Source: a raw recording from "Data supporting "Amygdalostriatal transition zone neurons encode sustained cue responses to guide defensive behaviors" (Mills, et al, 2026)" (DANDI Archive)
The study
The authors record neurons of the amygdalostriatal transition zone (ASt), between the amygdala and the tail of the striatum, in freely moving mice during tone discrimination or contextual fear conditioning, and ask how they represent threat and reward cues and how this relates to defensive behaviour.

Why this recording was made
It is one of many, not chosen for its content. Male Drd2-Cre mouse J904 is in the conditioned context on day 4; other recordings use a control context. A head-mounted one-photon Miniscope images a calcium indicator (not named) in Drd2-expressing ASt neurons; it brightens when a neuron is active. Left: fluorescence, mostly out-of-focus glow. Right: local change from each pixel's baseline (30th percentile in this clip), smoothed, with diffuse background subtracted; active cells are bright spots, paired light and dark edges residual motion. The clip covers 59.57 s from 196 s into the session, 178 frames about 0.34 s apart, each averaging 5 raw frames, so fast events are blurred. The movie is motion-corrected, cropped and enlarged; contrast is fixed within it. No stimuli are logged, behaviour is not shown, and scale is not recorded.

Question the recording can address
Do individual Drd2 neurons change activity while the mouse is in the conditioned context, and if so when, where and for how long?

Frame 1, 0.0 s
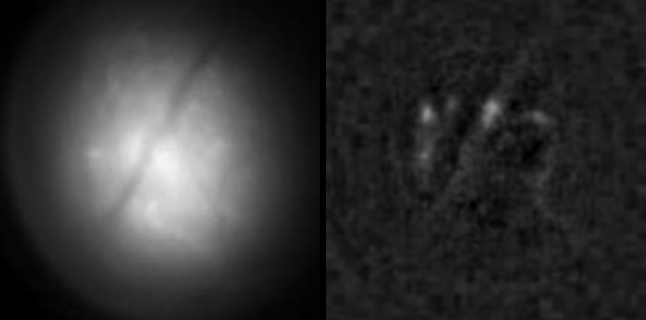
The Drd2-expressing neurons filmed here lie in the amygdalostriatal transition zone. By analogy with the rest of the striatum, most are probably GABAergic spiny projection neurons of the indirect-pathway type. Such cells usually rest hyperpolarised and fire sparsely, when enough cortical, thalamic or amygdala-related excitation converges on them, with dopamine acting through D2 receptors to dampen their excitability. Spiking opens voltage-gated calcium channels, and the indicator brightens as calcium enters, then dims as calcium is cleared, so each signal outlasts its spikes. The dark diagonal band is probably a blood vessel absorbing light over the tissue.

The mouse is in a place previously paired with threat, and the recording asks whether individual cells change their activity there without any logged cue.

A small subset is already active as the clip opens: one compact spot on one side of the vessel, with fainter neighbours, a strong elongated signal along the vessel, and a weaker one beyond it. These cells stand above their own baselines while most of the field stays quiet, consistent with sparse firing. The elongated signal could be two overlapping cells, or partly vessel motion. When these events began, and whether they relate to behaviour, cannot be told from this frame.

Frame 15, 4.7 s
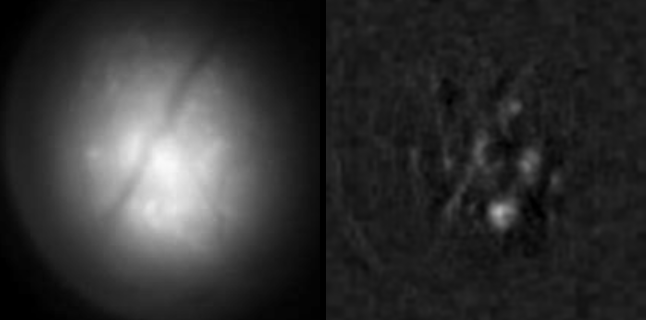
Activity passes from one small group of Drd2 neurons to another over these few seconds, rather than the population firing together. The cells active at the start dim by 1.7 s, as expected if their spiking stopped and calcium was cleared. By then a compact cell beyond the vessel has lit up with two fainter neighbours, one of which rises in the same frame at 1.3 s. Another cell close to the vessel flickers on at 2.0 s and fades. The compact cell is fading at 2.4 s, while the other neighbour stays bright. From about 3.0 s a second source beside it rises, having been silent at 2.4 s, so the signal that broadens, shifts and weakens by 4.7 s comes from at least two adjacent cells. A further neuron is barely visible at 4.0 s and the brightest by 4.7 s.

Each rise probably reflects a brief burst when converging excitation lifts a cell from its hyperpolarised rest. In dorsal striatum, co-activity during spontaneous movement is greater among nearby neurons (PMC12844889); whether that applies here cannot be told.

The streaks along the vessel and the thin dark line are probably residual motion or changing blood absorption, not neurons.

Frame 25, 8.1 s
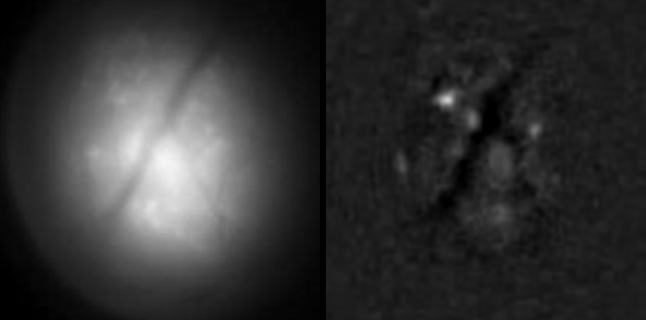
Activity moves on to other Drd2 neurons, again one or a few cells at a time. The cell beside the vessel, faint at 4.7 s and probably the one that flickered on at 2.0 s, is the strongest signal by 5.4 s, stays bright at 5.7 s, then fades and is almost gone by 7.4 s. In raw fluorescence it climbs within about 0.7 s and falls to half in a similar time, with a tail of about two seconds. This fits a short burst that loads the cell with calcium, followed by clearance and indicator unbinding. The broader source that was brightest at 4.7 s fades more gradually, perhaps because its firing tapers off or because several out-of-focus cells overlap.

Across the vessel, a quiet cell appears by 7.1 s and peaks near 7.4 s, while a weaker one at the field's flank brightens with it. This could reflect shared input, but a single coincidence cannot show that.

By 8.1 s the vessel has turned from faintly bright to dark, probably through tissue movement or changed blood absorption. New spots near it could be neurons, but the broad patch is less certain.

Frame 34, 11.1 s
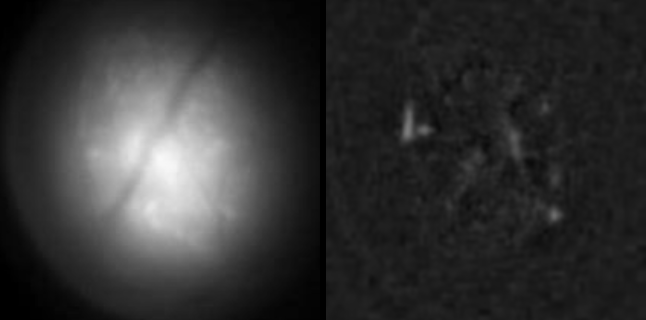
One Drd2 source at the field's flank stays active longer than its neighbours. It rises by 8.8 s, is strongest around 9.4 to 9.8 s and is still clear at 11.1 s, so its cell probably kept firing, or took in enough calcium to clear slowly. Its narrow, elongated shape could come from lens distortion near the edge, a neurite, or overlapping cells. A compact neighbour joins at 10.8 s, perhaps through shared input.

Elsewhere, turnover continues. The cell brightest at 8.1 s decays gradually and is nearly gone by 10.8 s, while one beyond the vessel fades by 9.1 s. Another beyond the vessel peaks near 9.4 s and is lost by 10.8 s, and a cell at the opposite flank is rising at 11.1 s.

The vessel's darkening and the broad patch beside it fade together by 10.1 s, suggesting that the patch was largely tissue movement or blood absorption. The new streak at 11.1 s follows a thin dark line, so it is probably similar.

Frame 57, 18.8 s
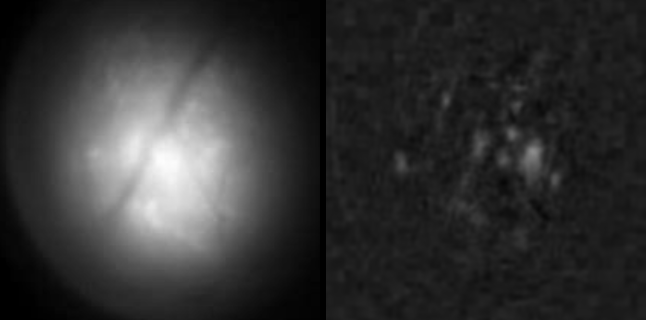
The Drd2 neurons fall nearly silent, then a larger set becomes active, still mostly in turn. The elongated flank source fades slowly to a trace by 14.8 s, while its compact neighbour peaks later, near 12.1 s, and is lost by 13.8 s. They are therefore probably separate sources, which weakens the shared-input idea. Another source, past the vessel's deep end, rises briefly and peaks near 12.8 s.

By 16.2 s two cells on opposite sides of the vessel have lit up. Both lie where cells burst earlier, the near-side one at 7.4 s and its partner beside the vessel at 5.4 s, so they have probably been re-recruited. The near-side cell, the stronger of the two and visible in the raw fluorescence, probably fired a dense burst: it rose within about 0.7 s and dims until only a weak remnant is left at 18.8 s. By 17.5 s its partner is nearly gone and several others beyond the vessel are active, then fading at 18.8 s. Two of these rise together at 17.5 s, as the same two sites did at 1.3 s, which could reflect a shared input.

A broad source beyond the vessel, below baseline at 14.8 to 16.2 s, is the strongest at 18.8 s. Ongoing firing may have paused and resumed in one or more cells, but tissue movement or background subtraction could also explain the dip. Behaviour is unknown, so this clustering cannot be tied to threat.

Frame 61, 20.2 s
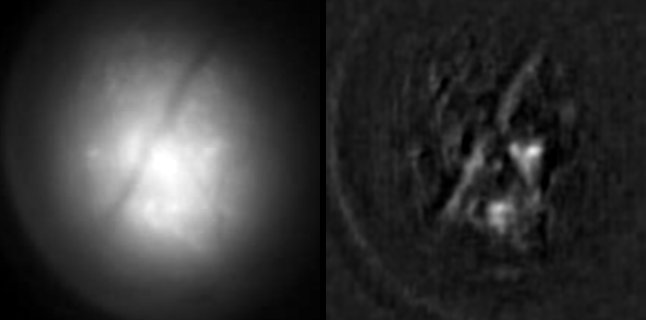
One Drd2 neuron beyond the vessel fires a strong burst as the whole tissue begins to shift. The broad source seen at 18.8 s sharpens into a compact core that is brightest around 19.5 to 19.9 s and also shows in the raw fluorescence, so the rise is probably real calcium entry into one cell, with dimmer surroundings from out-of-focus neighbours or its own processes. By 20.2 s it is dimming, while a compact neighbour, first faint at 19.9 s, has joined it. A separate broad source deeper in the same side appears by 19.9 s and strengthens. It lies where the broad source peaked at 4.7 s, so the same cell or cells have probably become active again. The smaller sources active at 18.8 s have mostly faded.

The streaks along the vessel and an arc at the lens edge grow together from 19.2 s, which points to movement of the brain relative to the lens, perhaps as the mouse moves. This overlap leaves the newest signals less certain, and behaviour is not shown.

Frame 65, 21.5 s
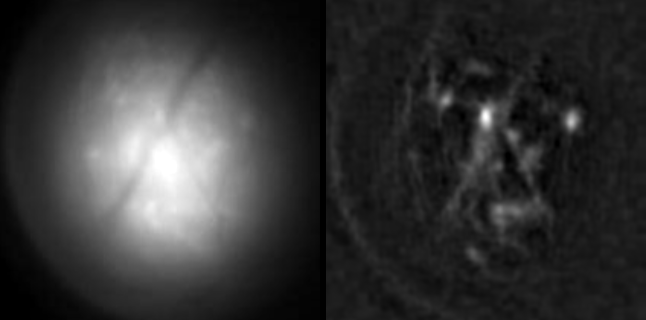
Two compact Drd2 neurons fire strong bursts on opposite sides of the vessel while the previously active group winds down. The flank cell beyond the vessel, a trace at 20.2 s, climbs through 20.9 s, peaks at about 21.2 s and is starting to fall in the raw fluorescence by 21.5 s. The cell at the vessel's near edge starts slightly later, at about 20.9 s, and is at a plateau from 21.2 to 21.5 s, so its firing has probably continued longer. Both show faintly in the raw fluorescence and stay bright as the vessel streaks and lens-edge arc fade, so calcium entry explains them better than movement. A third, weaker cell on the near side stands out by 21.5 s, where the near-side cell burst at 7.4 and 16 s. Their staggered onsets fit separate recruitment, although a shared input reaching cells of different excitability is possible.

The earlier burst cell and its neighbour dim steadily, as expected when firing stops. The deeper broad source spreads into a band by 20.5 s, then weakens along with the streaks, so part of it was probably tissue movement.

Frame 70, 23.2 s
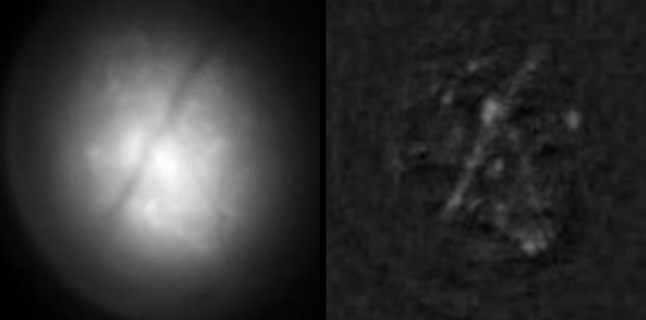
The two strong bursts end and their Drd2 neurons clear calcium, while only brief or weaker firing replaces them. The flank cell dims steadily from 21.5 s, while the cell at the vessel's near edge stays near its peak until about 21.9 s and then fades. Both remain visible at 23.2 s, so calcium clearance and indicator unbinding take well over a second. The near-edge signal also widens: its far end brightens abruptly at 21.9 s, at the site of the elongated vessel signal that opened the clip, while the first spot is still at its plateau. An adjacent cell has therefore probably joined, though vessel movement may add to it. A compact cell just across the vessel has a shorter event, peaking at 21.9 s and nearly gone by 22.9 s, which suggests a smaller calcium load.

The deep band fades as a textured patch appears beside it from 22.2 s. That could be new cells, but the lens-edge arc vanishes and the vessel streak sharpens over the same period, so shifting tissue is at least as likely. A small central source beyond the vessel, weak at 23.2 s, may be a newly active neuron.

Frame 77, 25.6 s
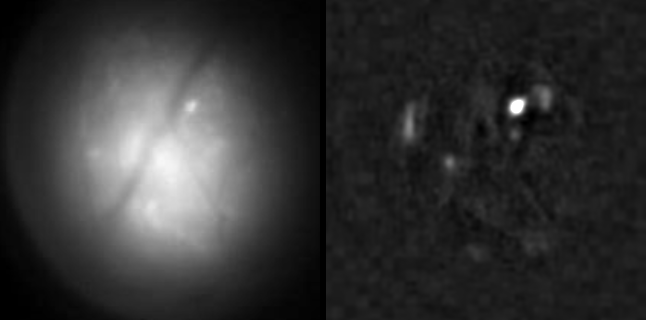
One Drd2 neuron just beyond the vessel fires a strong event in two surges while its close neighbour has a briefer one. The neighbour starts first, faint at 23.6 s, peaks around 24.2 to 24.9 s and is a trace at 25.6 s. The stronger cell is intense by 24.2 s and is again at its brightest at 25.6 s. The activity view saturates between, but its raw fluorescence falls to about half its final height by 24.9 s and then climbs again. Its neighbour rises to a second peak at 24.6 s as it falls, so a focus change does not easily explain the dip, and two bursts are more likely than one sustained discharge. It lies where a cell burst at 5.4 and 15.8 s. Their near-joint onset could mean shared input; their different later courses suggest separate cells with different drive or excitability. The dark halo comes from background subtraction, not inhibition.

Elsewhere the earlier cells clear. A deep source peaks near 24.6 s, a compact near-side cell lights up by 25.2 s, and an elongated flank source and another beside the bright cell are rising at 25.6 s. The flank source is where the slow event of 9 s occurred. The vessel streak turning dark is probably movement or changed blood absorption.

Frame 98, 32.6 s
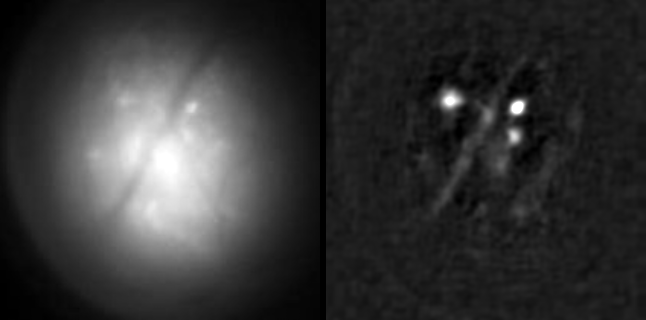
The Drd2 neurons fall almost silent, then one cell that has already burst fires again and others join it. The strong cell beyond the vessel is much dimmer by 26.9 s, a trace at 27.9 s and lost by 28.9 s. Its firing therefore probably stopped soon after 25.6 s, leaving calcium to clear, with raw fluorescence halving in about 0.7 s. Its flank-side neighbour is compact at 26.9 s and fades similarly. The elongated source on the near side declines more slowly, while a compact cell beside it appears at 26.3 s, is absent at 27.9 s and returns at 28.9 s, consistent with two short bursts.

By 30.3 s almost nothing is active. The strong cell starts again at 31.0 s and is intense by 31.6 s, so it can be re-recruited within seconds. Only at about 32.3 to 32.6 s do a near-side cell and the close neighbour that was active at 24 s light up, as the strong cell surges a second time. The pair therefore overlaps again but does not start together, so an input shared by all three could explain the later surge but not the strong cell's first one. The vessel streak brightens alongside, so tissue is also shifting, but these compact spots look like calcium signals.

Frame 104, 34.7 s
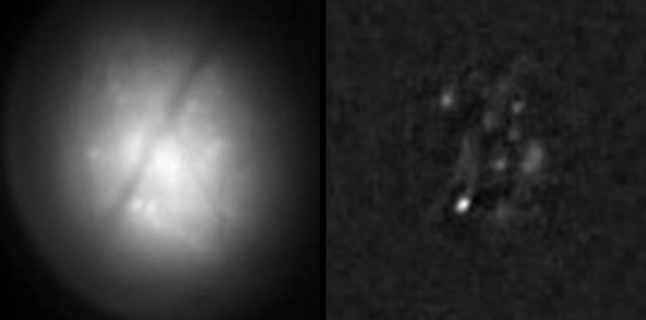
The Drd2 neurons that burst together now clear their calcium as activity passes to other cells. The strong cell beyond the vessel starts falling in raw fluorescence after 32.6 s and is a trace by 34.7 s; its close neighbour peaks around 33.0 s and fades alongside it, as does the near-side cell. This parallel decline suggests that firing stopped at about the same time, which fits shared input ending but does not prove it.

A third cell, deeper on the same side, is up by 33.3 s, peaks around 34.0 s and stays bright until 34.3 s. If these are GABAergic projection neurons, local collaterals are unlikely to pass bursts between them: in striatal slices GABA can depolarise a resting spiny neuron, but only towards about -60 mV, short of spike threshold (PMC10830145). Outside excitation therefore probably recruits each cell in turn. A spot at the vessel outlasts the bright streak and may be another neuron.

A compact cell beside the vessel's deep end appears at 34.0 s and is strong at 34.3 to 34.7 s, also visible in the raw fluorescence, consistent with a new burst. The broad source rising at the flank could be out-of-focus cells or tissue movement.

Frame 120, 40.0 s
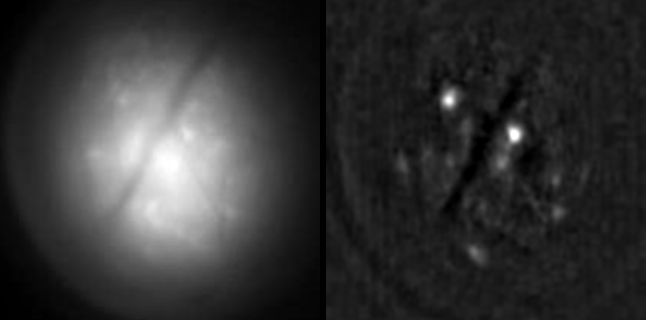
The Drd2 neurons pass through another near-silent spell, then two compact cells fire strongly on opposite sides of the vessel. The burst cell at the vessel's deep end is lost by 35.7 s, its raw fluorescence having halved in about 0.6 s, much like the other compact cells, so its firing was probably brief. By then a compact cell at the vessel's near edge and a broad source deeper across it have risen, the broad one where it was active at 4.7 and 20 s. Both fade, and almost nothing is active at 37.7 to 38.0 s.

Activity rebuilds one cell at a time. An elongated near-flank source appears by 38.4 s and is fading at 40.0 s. The near-side cell that burst at 32.6 s, faint at 34.7 s and then silent, is strong by 39.0 s and still bright at 40.0 s, so it was re-recruited within seconds. Beyond the vessel, the close neighbour of the cell that was intense at 24 and 32 s is itself intense at 40.0 s, while that stronger cell stays dark. The two can therefore be driven separately, which weakens the case for shared input to them. A weaker cell just deeper brightens alongside.

The vessel darkens and the lens-edge arc reappears, so tissue is moving and the fainter new spots are uncertain; the two strong cells also show in the raw fluorescence.

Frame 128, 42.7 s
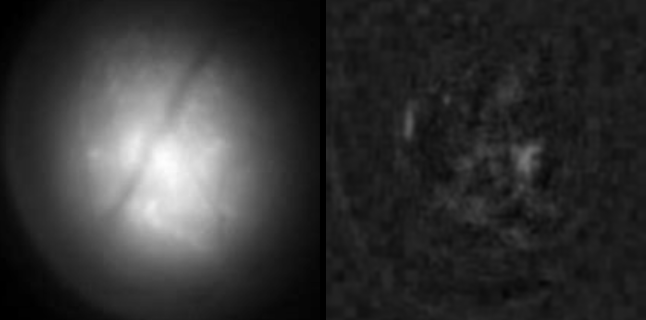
The Drd2 neurons that fired on opposite sides of the vessel stop within about half a second of each other and clear their calcium, leaving mostly weak activity. In raw fluorescence the near-side cell is already falling before 40.0 s, while its partner falls from 40.4 s; both are much weaker by 41.1 s. The partner is nearly lost by 42.4 s, and only a trace of the near-side cell remains at 42.7 s. The weaker cell just deeper than the partner strengthens slightly at 40.4 s and then fades, so it probably fired a little later or longer. The vessel's darkening and the lens-edge arc recede over the same period, so returning focus may have hastened the dimming of these cells and of the faint flank spots.

One narrow source at the near flank rises against this trend, faint at 41.1 s, strongest around 41.7 s and still present at 42.7 s. It lies where the slow, elongated source was active at 9 and 26 s, so the same cell or process has probably been recruited again. A source just deeper fades sooner, suggesting separate cells or processes. Beyond the vessel, a diffuse patch appears by 41.7 s and shifts toward the flank by 42.7 s. Its changing outline fits tissue movement or out-of-focus activity better than a single neuron's burst.

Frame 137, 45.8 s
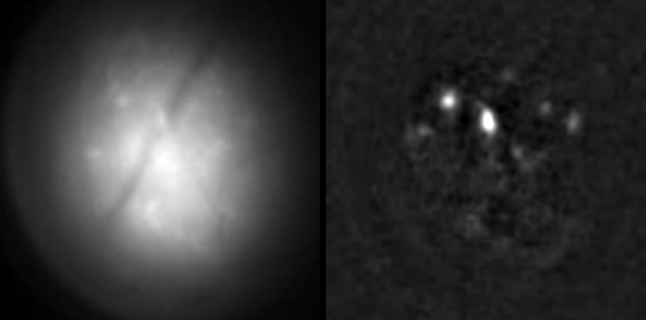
The Drd2 neurons leave their quiet spell one cell at a time, ending in two strong bursts at and beside the vessel. Beyond the vessel, two compact cells appear by 43.8 s and a flank cell by 44.4 s; these fade gradually, consistent with modest calcium loads. The flank cell is where one burst at 21 s. A cell at the vessel is clear at 44.4 s, intense by 44.8 s and still bright at 45.8 s, at the site of the near-edge burst of 21.5 s. It shows in the raw fluorescence, which falls only slowly from 45.1 s, and outlasts the vessel streak, so dense or repeated firing explains it better than movement. The near-side cell that burst around 39 to 40 s, a trace at 42.7 s, is strong again at 45.8 s after being undetectable at 45.1 s. Renewed excitation has probably re-recruited it, and it shows that a cell's silence here is temporary.

The diffuse patch grows as the vessel streak appears but dims while the streak persists. A compact spot at its edge is already distinct at 43.4 s, where a compact neighbour fired at 20.2 s, so it is probably a neuron of its own; movement and out-of-focus cells may account for the rest.

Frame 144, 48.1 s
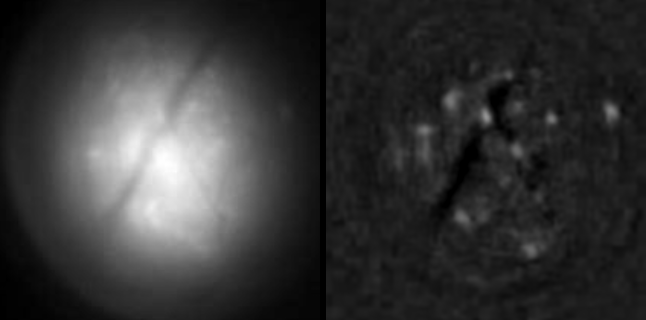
The Drd2 neurons hand activity to a third near-side cell, then all three strong cells clear their calcium as the tissue shifts again. This third cell, at the near flank, is faint at 45.8 s, peaks at 46.4 s and fades from 47.1 s, so it was probably recruited just after its two neighbours by its own burst of excitation. At 46.4 s the cell beyond the vessel that was intense at 24 and 32 s also fires, weakly and briefly. The cell at the vessel, though the brightest, drops to a trace by 47.5 s, while the near-side cell dims more slowly and is still visible at 48.1 s. Its raw fluorescence stays nearly flat from 46.4 to 47.5 s before falling, so it probably kept firing at a lower rate after the other stopped, although a focus change could also contribute.

A compact source far out on the opposite flank appears by 47.5 s and persists, faintly visible in the raw fluorescence, so it is probably a newly active neuron; a cell between it and the vessel fires briefly at 47.8 s. Over the same second the vessel darkens strongly and streaks form beside the near-flank cell. The weak deep spots, and the vessel cell's slight return at 48.1 s, could therefore be movement rather than firing.

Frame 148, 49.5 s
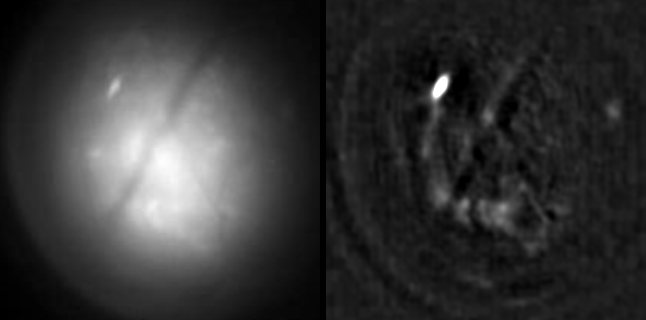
One Drd2 neuron on the near side fires the clearest burst so far while the cells that were active before it wind down. Its rise begins between 48.5 and 48.8 s in the raw fluorescence; the faint spot at 48.5 s comes from averaging neighbouring frames. It sits beside the fading near-side cell that burst at 45.8 s, clearly apart from it and sharper and more elongated, so this is probably a second cell rather than the first displaced. It is intense by 48.8 s and saturates the activity display by 49.1 s, yet keeps brightening in the raw fluorescence to 49.5 s. Calcium is therefore still building up, probably from dense, continuing spiking, and the sharp outline suggests a cell close to the focal plane.

The near-side cell is lost by 48.8 s, and the far-flank and vessel cells dim gradually as their calcium clears. The vessel's darkening recedes while lens-edge arcs form. A streak trailing from the burst cell runs parallel to these arcs, so it is more likely tissue movement than a neurite; the deep band strengthening at 49.5 s may mix movement with out-of-focus firing.

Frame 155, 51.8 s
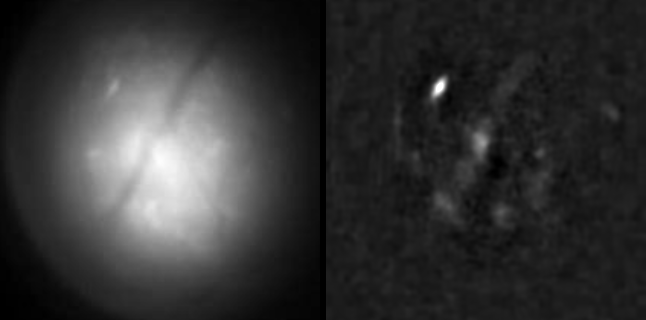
The Drd2 neuron that fired the clearest burst has probably stopped or slowed its spiking and is clearing calcium, while two other cells fire briefly. Its raw fluorescence falls after 49.5 s, yet it is still bright at 51.8 s, as expected when a large calcium load takes seconds to clear.

A compact cell at the vessel's deep end, probably the one that burst at 34 s, and another toward the flank beyond the vessel both rise by 49.8 s. They peak around 50.1 to 50.5 s and show in the raw fluorescence. The deep-end cell fades to a trace by 51.2 s, the other more slowly. Their close onsets could reflect shared input, although they also coincide with movement.

The streak trailing from the burst cell fades with the lens-edge arcs, supporting movement. Within the deep band, a discrete source outlasts them, so neuronal firing probably contributed there. A signal at the vessel, strongest around 51.5 s, may be a newly active cell, but a faint streak forms alongside it.

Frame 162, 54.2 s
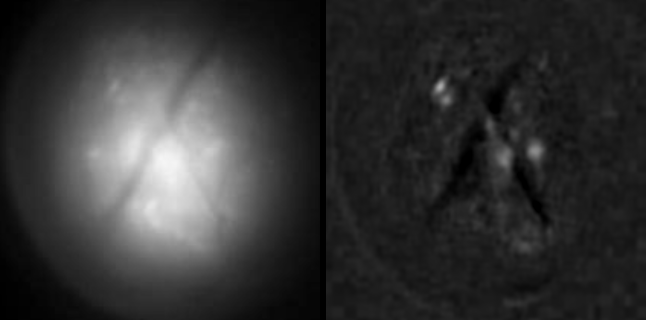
The Drd2 neuron that fired the clearest burst keeps clearing its large calcium load as activity passes to a neighbour and then to cells beyond the vessel. It is still bright at 52.5 s and much dimmer by 54.2 s, more than four seconds after its peak. A second compact cell touching it has lit up by 53.2 s and is fading by 54.2 s. It lies where the near-side cell burst at 45.8 s, and its raw fluorescence jumps from below baseline within about 0.7 s while the tissue hardly moves, so that cell has probably been briefly re-recruited.

Beyond the vessel, a small signal comes and goes from 52.2 s and fades after 53.5 s, at the site of the cell that was intense at 24 and 32 s, which this time probably fires only weakly. As it fades, another compact cell rises, faint at 53.5 s and strong by 53.8 to 54.2 s, consistent with a new burst.

The signal at the vessel fades with the bright streak by 53.2 s, so my suggestion of a newly active cell there is now weaker. The vessel and a second dark line, possibly another vessel, then darken sharply. The elongated signal where they meet is therefore probably movement, although it lies close to the vessel cell that burst at 44.8 s, and the central source beside them remains uncertain.

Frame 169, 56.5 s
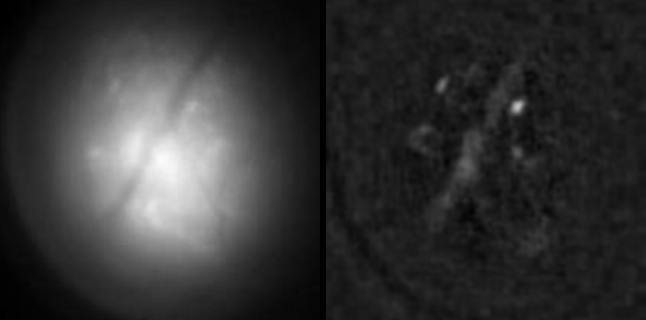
Two Drd2 neurons beyond the vessel burst in turn while the near-side pair keeps winding down. The first, compact and sharp, stands out by 54.9 s, is brightest at 55.2 s and is weak by 56.5 s; it lies where the compact spot fired at 43.4 s. A second, closer to the vessel, appears by 55.9 s and is strong by 56.2 to 56.5 s, visible in the raw fluorescence too. It is at the site of the cell that was intense at 24 and 32 s, so that cell has probably been recruited again, less strongly. The first outlasts the darkened vessels and the second rises after they recede, so calcium entry explains both better than movement. Their staggered timing fits separate recruitment.

The cell that was strong at 54.2 s merges into a broad glow and is lost by 55.9 s. The uncertain central source spreads and vanishes with the dark lines, so it was probably mostly movement.

One of the touching near-side pair, probably the clearest-burst cell, is still visible at 56.5 s, seven seconds after its peak; low-rate firing may be slowing its decline. The vessel now brightens, so the faint ring-like near-flank signal may be movement.

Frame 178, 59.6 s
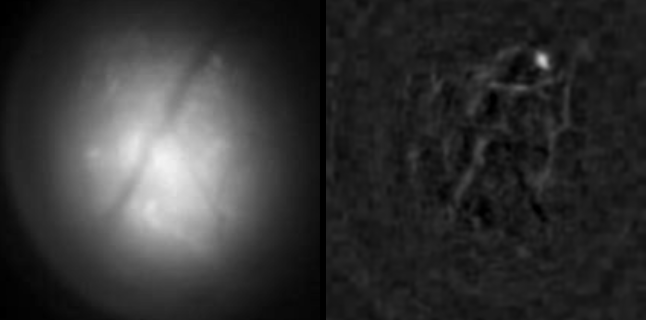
The Drd2 neurons end the clip as they began it, with one or a few cells bursting in turn. The cell beyond the vessel that was strong at 56.5 s has dropped sharply by 57.2 s, so its firing was probably brief. By then a compact near-flank cell has lit up where I saw the ring-like signal, so that signal may have included its onset rather than only movement; it fades by 57.9 s. The lingering near-side cell stays visible until then, before streaks obscure it.

By 59.2 s a branching web of bright and dark lines spreads across the field, probably small vessels shifting relative to their baseline position. A compact cell at one end of the main vessel appears with them, but strengthens at 59.6 s and shows in the raw fluorescence while the lines hardly change, so it is probably firing.

Across this minute, individual cells clearly switch on for about one to several seconds, some repeatedly. Without behaviour or the control context, this cannot be tied to threat.

